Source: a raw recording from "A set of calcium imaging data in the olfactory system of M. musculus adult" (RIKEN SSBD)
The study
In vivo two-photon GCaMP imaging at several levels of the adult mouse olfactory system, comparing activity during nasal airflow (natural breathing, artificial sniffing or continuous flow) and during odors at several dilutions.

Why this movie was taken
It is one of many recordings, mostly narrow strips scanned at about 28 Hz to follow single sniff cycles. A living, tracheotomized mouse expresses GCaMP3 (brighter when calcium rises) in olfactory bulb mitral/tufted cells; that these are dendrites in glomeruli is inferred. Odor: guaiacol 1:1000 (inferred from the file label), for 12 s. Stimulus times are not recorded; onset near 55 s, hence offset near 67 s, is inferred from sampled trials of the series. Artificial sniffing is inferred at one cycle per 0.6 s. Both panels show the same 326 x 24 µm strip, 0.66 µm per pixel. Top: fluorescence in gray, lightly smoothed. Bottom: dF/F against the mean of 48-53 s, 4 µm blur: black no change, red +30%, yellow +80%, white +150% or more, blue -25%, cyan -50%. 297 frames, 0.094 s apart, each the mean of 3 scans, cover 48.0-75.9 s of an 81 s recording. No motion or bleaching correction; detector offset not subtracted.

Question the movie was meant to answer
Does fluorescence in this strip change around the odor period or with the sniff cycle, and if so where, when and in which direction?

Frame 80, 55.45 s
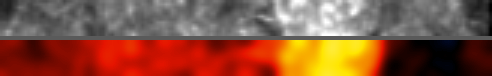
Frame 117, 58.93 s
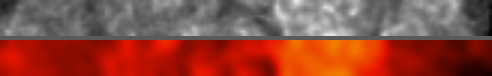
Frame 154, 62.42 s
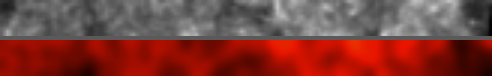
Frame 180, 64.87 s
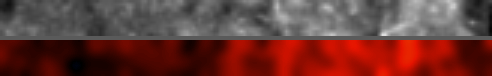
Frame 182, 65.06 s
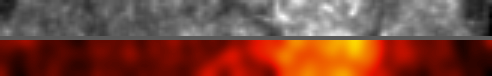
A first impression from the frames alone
Odor separates the sniff timing of glomeruli that airflow alone drives together. Seen: before the odor the compartments peak within about 0.02 s of each other. During it the leader peaks about 0.12 s before the far end and 0.14-0.2 s before the end neighbour. Near 64 s the neighbour lags by 0.2-0.3 s, almost opposite phase. Late in the recording the two ends peak together again. Known: odor-specific latencies within the sniff occur in mitral/tufted cells. Inference: receptor sensitivity, slower odor transduction or feedforward inhibition sets each delay. The neighbour falls before the leader's steep rise, so the leader need not be what stops it.

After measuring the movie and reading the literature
Odor pulls apart glomeruli that airflow synchronizes
In one strip of a living mouse's olfactory bulb, three compartments that brighten together with each sniff of plain air took a fixed order during guaiacol in 4 of 4 trials, one peaking about 0.07 s earlier than before and two peaking about 0.04 and 0.1 s later.

What could not be tested comes first: there is no odorless-flow control, airflow trace, other odor or dose, other field, or receptor-terminal recording among the movies, and the probable source paper could not be read. The finding covers three compartments in one strip, in four guaiacol trials.

Within that, it is firm. In plain air the compartments brighten together at each sniff: in FOV1_5 they peak within 18 ms of each other. During odor the order becomes leader, far end, neighbour in 35 of 36 two-sniff blocks; the far end lags by more than 80 ms in 36 of 36 odor blocks and 0 of 20 earlier ones. In FOV1_5 the lags are 115 and 174 ms. Against the first reader, antiphase near 64 s is not reached, and the two ends meet only briefly after the odor.

Both sides move: the leader advances 65-78 ms, the far end is delayed 37-44 ms and the neighbour 88-106 ms. The leader is first from the first odor sniff.

Processing did not create this. Simulated scans averaged by three return the true lag; removing presumed spill from the leader lengthens the neighbour's lag; sniff-locked motion is under 0.2 pixel. Simulated GCaMP3 kinetics only advance peaks, and measured phase barely follows brightness in the leader and far end. Kinetics, with the uncorrected offset, may account for part of the leader's advance, not for the delays.

Mechanism is untested. Receptor sensitivity, transduction or inhibition would all fit. The neighbour brightens when odor stops, which suggests release from inhibition, but its oscillation is not reduced in the first seconds of odor when it already lags, and in FOV1_1 the rebound is slight. That counts against simple suppression.

Both ends remain late after the odor: far end 35-42 ms, neighbour 70-90 ms, in 4 of 4 trials. Residual odor is the simplest account. A clock step is only moderately disfavoured, because the undelayed regions oscillate weakly then.

The core finding is very probably the headline of the dataset's own paper, whose title is 'Mechanosensory-based phase coding of odor identity in the olfactory bulb' (title seen; link inferred, since the record names none). The nearest paper opened, PMC7378796, describes odor-evoked phase shifts against sniff-locked baseline activity, and PMC8059884 gives glomerular latencies of the same size. Only the delay outlasting the odor was not found in print, in an incomplete search.

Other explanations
GCaMP3 kinetics as the whole cause: about 5%. Simulation with assumed parameters shifts peaks only earlier, 2-56 ms, under about 20 ms at the leader's measured size, and gives no delay. Leader and far-end phase vary by at most about 14 ms while mean F falls by a third or less. Against me: the uncorrected detector offset makes true responses larger, so up to a few tens of ms of the leader's advance could be kinetic; and the neighbour's post-odor phase varies more (-41 to +30 ms, slopes -76 to +63 ms per F0, no consistent sign).

Optical spill from the leader: under 3%. Removing 5-20% of the leader from the neighbour makes the lag longer (e.g. 173 to 190-225 ms in FOV1_5, 4/4 trials).

Averaging of 3 scans, smoothing or display: excluded as the cause of the mean lags. Synthetic 28 Hz scans averaged by 3 return lags of 0, 40, 115 and 174 ms to within 1 ms, +/-10 ms per fit. All compartments are scanned together and averaged alike.

Motion: sniff-locked shift is 0.02-0.19 px (0.66 um per px), with a 1-2 px positive control recovered; there is a 0.7-1.0 px lateral drift after odor. Too small to make 30% pulses or opposite shifts in regions tens of um wide.

Altered airflow at valve switching: not excluded as a contributor (about 10%). A changed sniff waveform could add a common delay.

Clock step at onset: cannot separate compartments, but could imitate the far end's lasting delay. Against: middle region after odor -25 to +17 ms and leader -29 to -2 ms, but with SE 10-27 ms on oscillations of 2-3%, so only moderate evidence.

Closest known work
Nearest opened: PMC7378796. Same: sniff-locked baseline rhythm and a section on odor-evoked phase shift in putative mitral cells, citing phase advance. Different: natural breathing, single-cell voltage recording for the odor part, and no neighbouring glomeruli moving in opposite directions in the passages read.
PMC8059884 (opened): glomerulus- and odor-specific latencies of glutamate input to mitral/tufted dendrites (10-90% range -70 to 87 ms), matching receptor terminals. Same scale; no air-only phase comparison in the passages read.
PMC13066794 (opened): long-lasting, anti-correlated activity after odor end. Related to the aftereffect; no sniff phase in the passages read.
PMC3610170 (opened): glomerular sniff-triggered averages; no phase shift in the passages read.
PMC12236928, PMC6986879 (opened): no matching passages. PMC7873010 (opened): only a reference-list match.
Iwata et al. 2017: not opened, title only; probable source.
Left as possibly new: only the delay that outlasts the odor.

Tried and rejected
Clock drift (0.6012 s instead of 0.6 s cycle) to explain the far-end delay: rejected, phase is flat before odor and again from 56 to 75 s. Kinetics, spill, motion and sampling as main causes: rejected. Strict antiphase near 64 s: not reached. Full realignment of the ends after odor: not supported. Simple suppression of the neighbour from odor onset: not supported by its amplitude. A first motion script failed and was replaced.

